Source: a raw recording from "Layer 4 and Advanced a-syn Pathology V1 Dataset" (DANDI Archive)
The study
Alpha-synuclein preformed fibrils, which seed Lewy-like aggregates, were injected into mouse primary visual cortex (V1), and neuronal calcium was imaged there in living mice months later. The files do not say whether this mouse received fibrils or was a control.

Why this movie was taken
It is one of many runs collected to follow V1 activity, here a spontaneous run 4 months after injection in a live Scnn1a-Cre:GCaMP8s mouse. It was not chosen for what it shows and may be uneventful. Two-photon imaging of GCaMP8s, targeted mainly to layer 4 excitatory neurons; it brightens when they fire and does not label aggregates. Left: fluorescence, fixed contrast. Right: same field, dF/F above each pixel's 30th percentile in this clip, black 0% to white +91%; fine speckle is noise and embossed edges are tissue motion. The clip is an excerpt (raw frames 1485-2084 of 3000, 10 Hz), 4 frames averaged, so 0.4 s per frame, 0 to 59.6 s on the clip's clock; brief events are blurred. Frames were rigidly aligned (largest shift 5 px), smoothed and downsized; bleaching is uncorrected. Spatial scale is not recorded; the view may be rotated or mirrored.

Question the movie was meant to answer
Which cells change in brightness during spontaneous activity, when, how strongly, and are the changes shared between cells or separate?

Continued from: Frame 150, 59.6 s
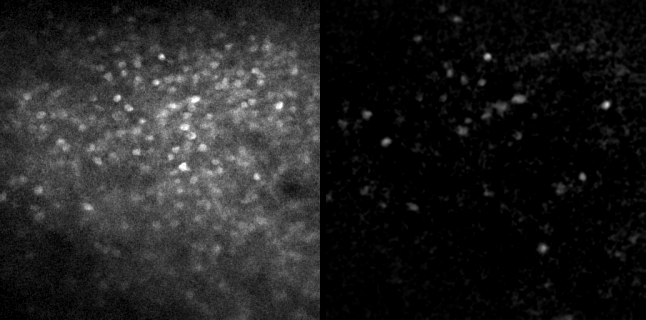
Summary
Layer 4 excitatory neurons in V1 fire from a mix of thalamic drive, local recurrent excitation, inhibition and behavioural state. Spikes admit calcium, GCaMP8s brightens, and the signal falls as calcium is cleared. Over this minute, activity was sparse and passed between changing sets of neurons. Some bouts were long: an upper-central cell stayed very bright from 12.0 to 18.0 s, and a core group was active from about 34 s into the mid-40s, with its last strong member lasting until about 48.8 s. Others were brief, such as the central burst at 51.2 s, which had faded by 52.4 s.

A broad haze, probably largely neuropil activity, pulsed irregularly throughout, with strong examples near 2.8, 6.0, 9.6, 12.8, 16, 18, 20, 25.6, 28, 35.2, 41.2, 44, 51.2 and 56.4 s. It often ended within a second while selected somata stayed bright. Lulls near 11, 27 and 53 s separated some episodes. Clear tissue displacement accompanied the haze near 17 to 19 s and 50 s, and slighter shifts those near 25, 44 and 56 s, but several other episodes came with steady tissue.

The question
The movie answers this in good part. It shows which somata change and roughly when: scattered cells at 0.0 s, a different set at 33.6 s, a partly retained set at 44.8 s and another mixture at 59.6 s. Changes are both shared and separate. The haze rises around many cells together, best seen at 35.2 s, when the tissue is steady. Somatic onsets also cluster more than independently shifted traces predict, even with the moving frames left out: about fifteen cells switch on together at 9.6 s and at least eight at 12.0 s. Yet single neurons rise, fall and last on their own schedules, most convincingly in the low-haze frames at 33.6 and 44.8 s. Less active somata gain only about a third of the contrast that a uniform brightening would give as haze rises, so the haze is mostly added signal. Strength is only approximate: the brightest cells reach the +91% display limit, and sustained firing can raise a cell's own baseline, making it look dark later. Averaging over 0.4 s prevents exact onsets, spike counts or finer synchrony.

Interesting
1. The same neurons return in different episodes. One upper-flank cell leads at 0.0 s and is bright again at 59.6 s; the upper-edge cell is active near 0, 28 to 42 and 59 s; and six of the fifteen cells that switch on at 9.6 s were among the opening group. These could be preferred members of local ensembles or simply excitable cells. Recurrence is fairly certain, ensemble membership is not. Test co-activity across the full run against time-shuffled traces, then stimulate members optogenetically.

2. Broad haze sometimes coincides with tissue displacement, as near 18 and 50 s, but rises as strongly at 2.8, 9.6 and 35.2 s with little or none. Neuropil signals in mouse V1 are known to fluctuate coherently over at least 200 µm and to depend on brain state [PMC5519560]. Movement or arousal may recruit some episodes, but image motion alone does not make the haze; its cause is uncertain. Record running and pupil size with an activity-independent fluorophore.

3. A core group stays active for over ten seconds, across several haze episodes and without a lasting focus change. Recurrent excitation or lasting arousal could sustain it. Persistence is fairly certain, mechanism speculative. Silencing thalamic input would test local maintenance.

